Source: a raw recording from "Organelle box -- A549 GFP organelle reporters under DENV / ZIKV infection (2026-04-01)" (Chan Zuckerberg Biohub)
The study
Live A549 human lung adenocarcinoma cells, each well carrying one GFP-tagged organelle marker, were imaged in 3D on a spinning-disk confocal, either uninfected or in wells given Dengue or Zika virus. Filming began a few hours after virus was added to the infected wells; no dose is given.

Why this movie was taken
It is an uninfected control field (well B2), one of 6 such fields for this marker, to set beside 17 Dengue and 16 Zika fields. Two grey panels show the same field. Left: GFP-tagged TOMM20, marking the mitochondrial outer membrane, as a maximum projection that may not span the full cell depth, with gamma 0.7; the brightest parts can saturate. Right: label-free phase, one plane, reconstructed from brightfield. There is no nuclear, membrane or infection marker. Scale 0.352 µm per pixel. Only 4 frames, at 0, 6, 12 and 18 h after the first, so cells can move, divide or detach unseen between them. Contrast is fixed; bleaching, drift and focus are uncorrected. Fields of one well may overlap and are not independent replicates. The field was not chosen for what it shows.

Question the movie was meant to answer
Without virus, what do the mitochondrial marker's distribution and brightness, and the cells' shape, number and arrangement, look like over 18 h, and do they change?

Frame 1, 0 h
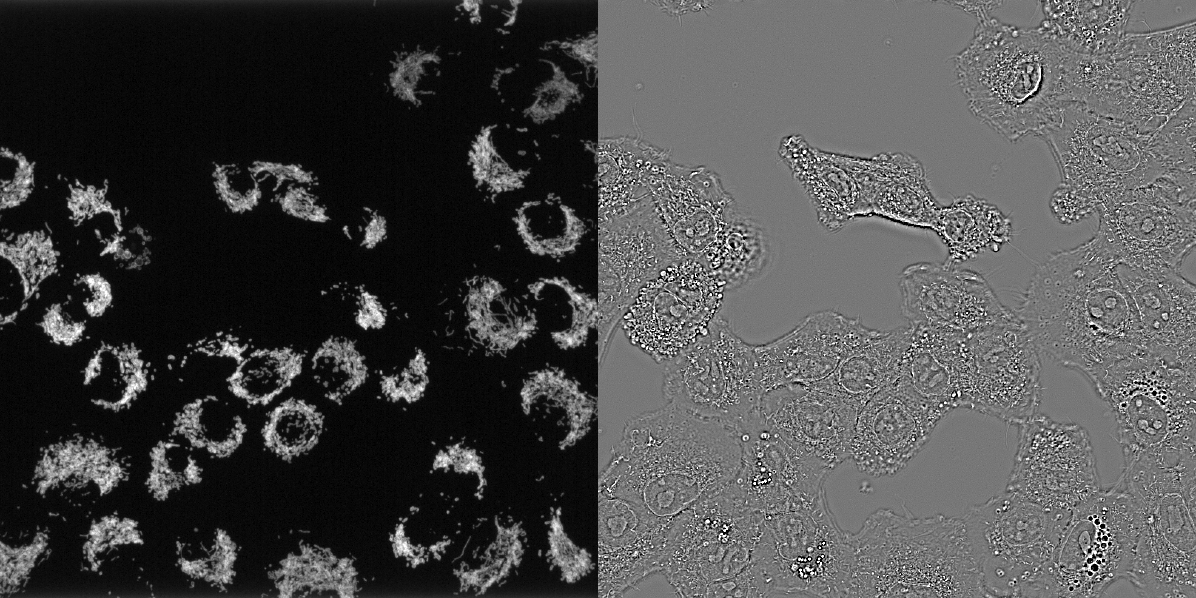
These A549 cells, an alveolar-derived cancer line that grows as an adherent epithelium, are in a subconfluent, mostly healthy-looking state. Flattened cells with clear nuclei and nucleoli join into islands and leave open substrate into which they could spread or divide. TOMM20 belongs to the complex that imports proteins through the mitochondrial outer membrane, so the tag outlines the organelles but does not report their membrane potential or ATP output. Mitochondria normally move along microtubules, fuse and divide. Here they form dense mats of short rods and tubules gathered in rings or crescents around dark nuclei, with only scattered pieces reaching the thin cell margins. Marker brightness differs modestly between cells, probably through expression level or cell thickness.

A few cells stand apart. A rounded, granular cell at the edge of the left island carries dim, ring-shaped mitochondria, suggesting swelling and stress or early death without virus. Some others hold clusters of large vesicles, perhaps lipid droplets or vacuoles, which the phase image cannot distinguish.

In other work, flaviviruses remodel the ER, alter mitochondrial shape and can kill cells. This field asks how much the network, cell number and arrangement change from growth, migration and background death alone.

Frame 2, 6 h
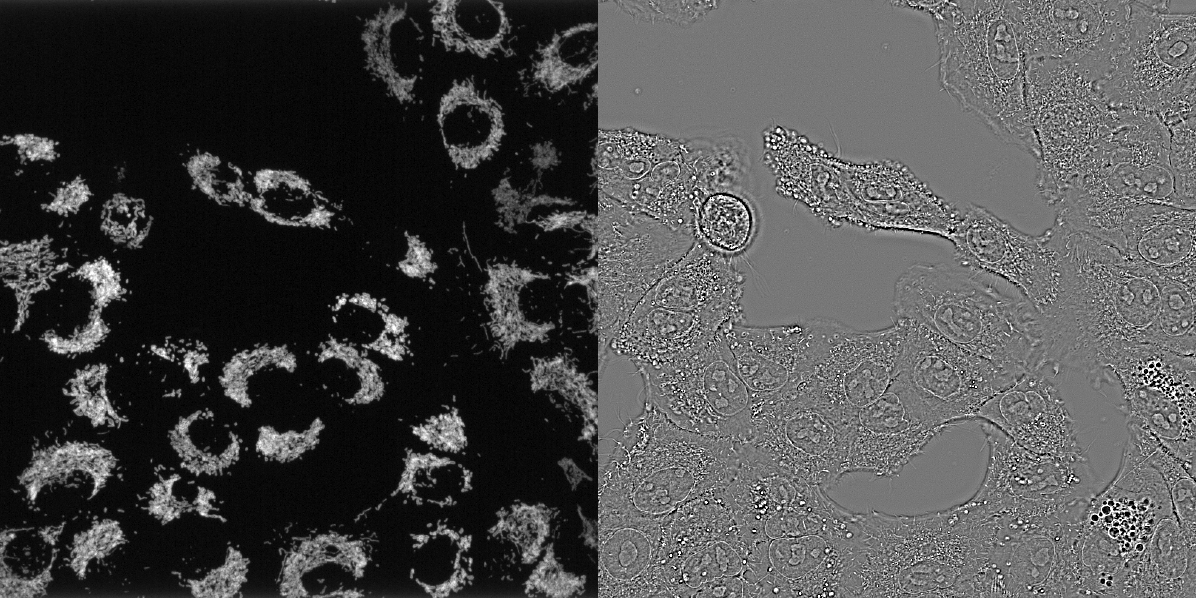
The cells are spreading and rearranging into a more continuous sheet, with open substrate falling from about 31% to 24% of the field. The small central group has elongated, and the cell at its end has flattened and now reaches the right-hand island, while cells below have pushed into neighbouring gaps. Crawling lamellae probably drive this, perhaps helped by division, although six-hour gaps prevent tracing every cell.

At the left island's edge, a cell has rounded up to about 18 µm, with a sharp rim and thin retraction fibres still anchored to the substrate. Its mitochondria remain bright threads distributed around and through the cell body. This suggests mitosis, but without a DNA marker early detachment remains possible. It is probably not the granular cell seen earlier: a blurred granular body with only faint specks of TOMM20 now sits just above it, out of the focal plane. If that is the same cell, it has lifted and lost most of its visible marker, which strengthens the death reading.

Elsewhere mitochondria remain perinuclear, many in one-sided crescents, and isolated long tubules extend toward the periphery, as expected for transport along microtubules. No field-wide fragmentation or clear loss of TOMM20 brightness is evident. Vesicle-laden cells persist at the right, so their vesicles do not signal rapid death.

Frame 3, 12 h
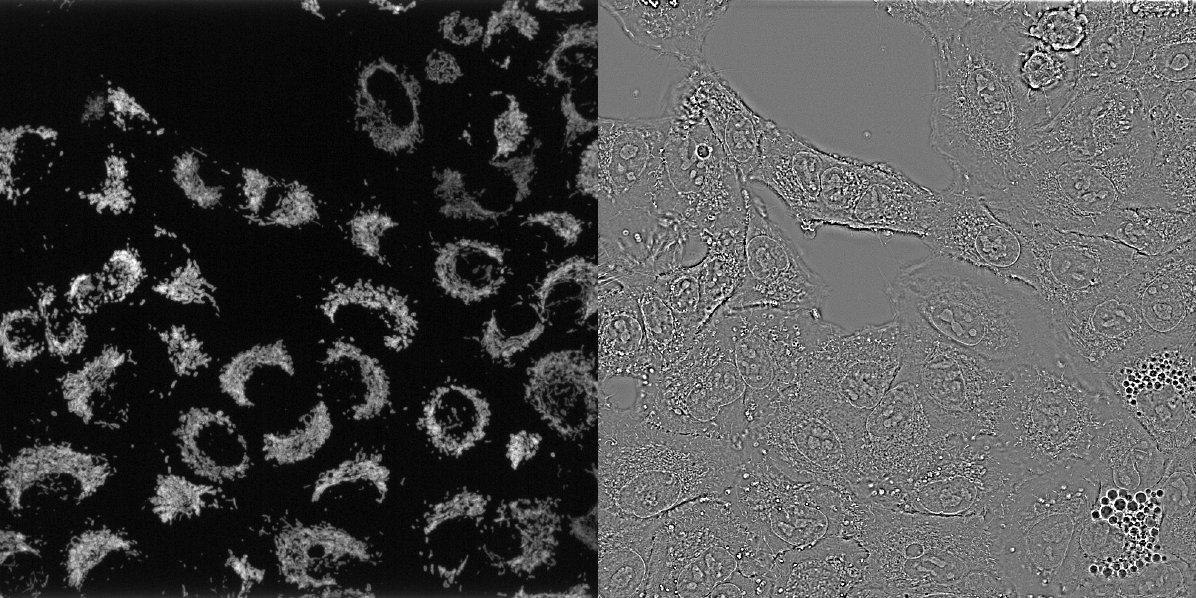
The cells have closed much of the open substrate, which halves from about 24% to 12% of the field. The left island now meets the central group, leaving a smaller enclosed gap, and the crescent-shaped gap lower down is covered. Spreading and migration probably did much of this, with division adding cells.

The rounded cell at the left island is gone, and spread cells with TOMM20-labelled networks occupy its surroundings. Mitosis and respreading fit best, though its daughters cannot be identified and detachment remains possible. A granular clump with a dim TOMM20 patch lies against the cell bridging to the central group, probably the remnant of the dying cell carried along. Near the top right, two adjacent small rounded cells with blebbed outlines keep threadlike mitochondria, unlike that dying cell's rings, so they are probably daughters after cytokinesis; early death is not excluded.

Below the left island's former rounded cell, compact neighbours carry short, separate mitochondria where long parallel tubules lay earlier. This could reflect post-mitotic fission or cell replacement. A small cell between the two vesicle-laden cells holds bright, swollen, ring-outlined mitochondria beside an intact nucleus, perhaps local stress. Crescents persist elsewhere, so these changes are local. TOMM20 networks are about 11% dimmer than six hours earlier without collapsing, which could be focus or projection depth rather than loss of protein. The largest vesicles of the lower-right cell have widened from about 2 to 3 µm, perhaps through growth or fusion, although focus could contribute.

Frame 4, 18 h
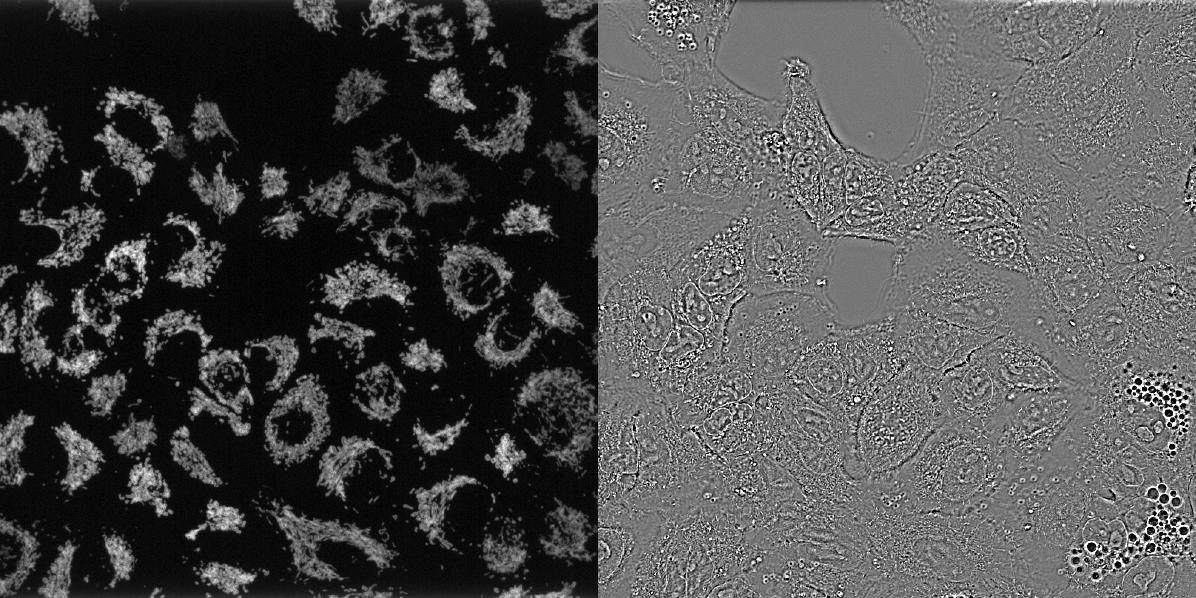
The cells are now packing into a nearly confluent sheet, with about 7% of the field still open. The enclosed gap has shrunk from about 900 to 500 µm² as its bordering cells converged, probably by lamellipodial spreading. The larger upper gap also narrows but stays open, and a bridge cell extends a narrow process with a ruffled tip into it, while the nuclei of the central group press closer together. TOMM20-labelled networks are more numerous and often more compact, which suggests division and crowding, though migration into the field could contribute.

The two rounded cells near the top right are gone, and flat cells with spread networks occupy the area. Respreading daughters now seem likelier than death, but detachment was not excluded. A granular clump with a dim TOMM20 patch still lies beside the central group, so the probable cell remnant has not been cleared.

Crescents and rings have been reoriented or replaced, while perinuclear clustering persists. Short, separate mitochondria remain in the left cluster and appear in some central cells, and the small cell between the vesicle-laden pair still has swollen mitochondria. Other cells keep long tubules, and isolated mitochondria still measure about 1.8 µm, so this is cell-to-cell variation without field-wide fragmentation. TOMM20 networks are now nearly a fifth dimmer than at the start, in every part of the field, but total signal is higher because more networks are present; focus or projection depth could explain the dimming. Vesicle-laden cells survive at the right, and another at the upper left, only partly in view six hours earlier, is now seen more fully, without virus.

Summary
Uninfected A549 cells spread, crawl and probably divide, filling most of the open substrate, while their mitochondria stay gathered around nuclei and send some tubules outward, as expected for transport along microtubules. At 0 h the cells form islands separated by open substrate, with TOMM20-labelled rings and crescents beside the nuclei, and one granular cell with dim, ring-shaped mitochondria looks stressed or dying. By 6 h the central group has elongated to meet the right-hand cells, and a different cell at the left island has rounded up, probably for mitosis. By 12 h the left and central groups have joined, the lower gap has closed, and two small rounded neighbours sit near the top right, probably new daughters. By 18 h flat cells occupy that site, and the sheet is nearly confluent, apart from a small pocket and a narrowed upper gap. A granular clump with faint TOMM20, probably the dying cell's remnant, is still present. The networks become more numerous and often more compact, and each is on average dimmer, but no general fragmentation appears. Some left-cluster cells hold short mitochondria at 12 and 18 h, and one small cell has swollen ones, while others elsewhere keep long tubules.

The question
The movie answers this partly. Separate mitochondrial clusters rise from about 35 to 64, which fits growth, although clusters are not cells and migration can add some. Three other fields of the same well also gain clusters. Cells change from spread islands to a crowded sheet: open substrate falls from about 31% to 24%, 12% and 7%, fastest between 6 and 12 h. TOMM20 stays perinuclear and cell-to-cell variable in all four frames, and isolated mitochondria keep a median length near 1.8 µm. Network brightness drops by nearly a fifth, mostly after 6 h, while total signal rises by about 16%. The other three fields end within a few percent of their starting brightness, so bleaching common to the well is an unlikely cause; focus, projection depth or local expression could be. Crowding, local shortening and a dimming of this size therefore occur without virus. Six-hour gaps hide divisions and deaths, and fields of one well cannot give the full control range or show a viral effect.

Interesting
1. Two vesicle-laden cells at the right persist while their largest vesicles widen, from about 1.7 to 2.8 µm in the lower cell, mostly between 6 and 12 h, and from about 1.2 to 2.3 µm in the upper cell through 18 h. Lipid-droplet growth or vacuole fusion could explain this. I am fairly confident of enlargement, although focus affects size, but not of identity. BODIPY and LysoTracker, with z-stacks, would separate them.

2. The upper of these cells has a broad, dimmer TOMM20 network with dark holes at 12 and 18 h, unlike its crescent at 0 h. TOMM20 is modestly lower over the vesicles than just around them, so vesicles may displace mitochondria, though the nucleus accounts for part of the hole and a thicker cell may blur the projection. Confidence is moderate. Co-imaging vesicles with TOMM20 in 3D would test it.

3. A cell bordering the central gap carries its mitochondrial crescent mainly on the gap-facing side of its nucleus at 12 h. This could reflect migration polarity or simply centrosome position. Confidence is low, because crescents in crowded cells point in various directions. Tracking nuclei, centrosomes and mitochondria every few minutes, with and without microtubule or kinesin inhibition, would distinguish these.

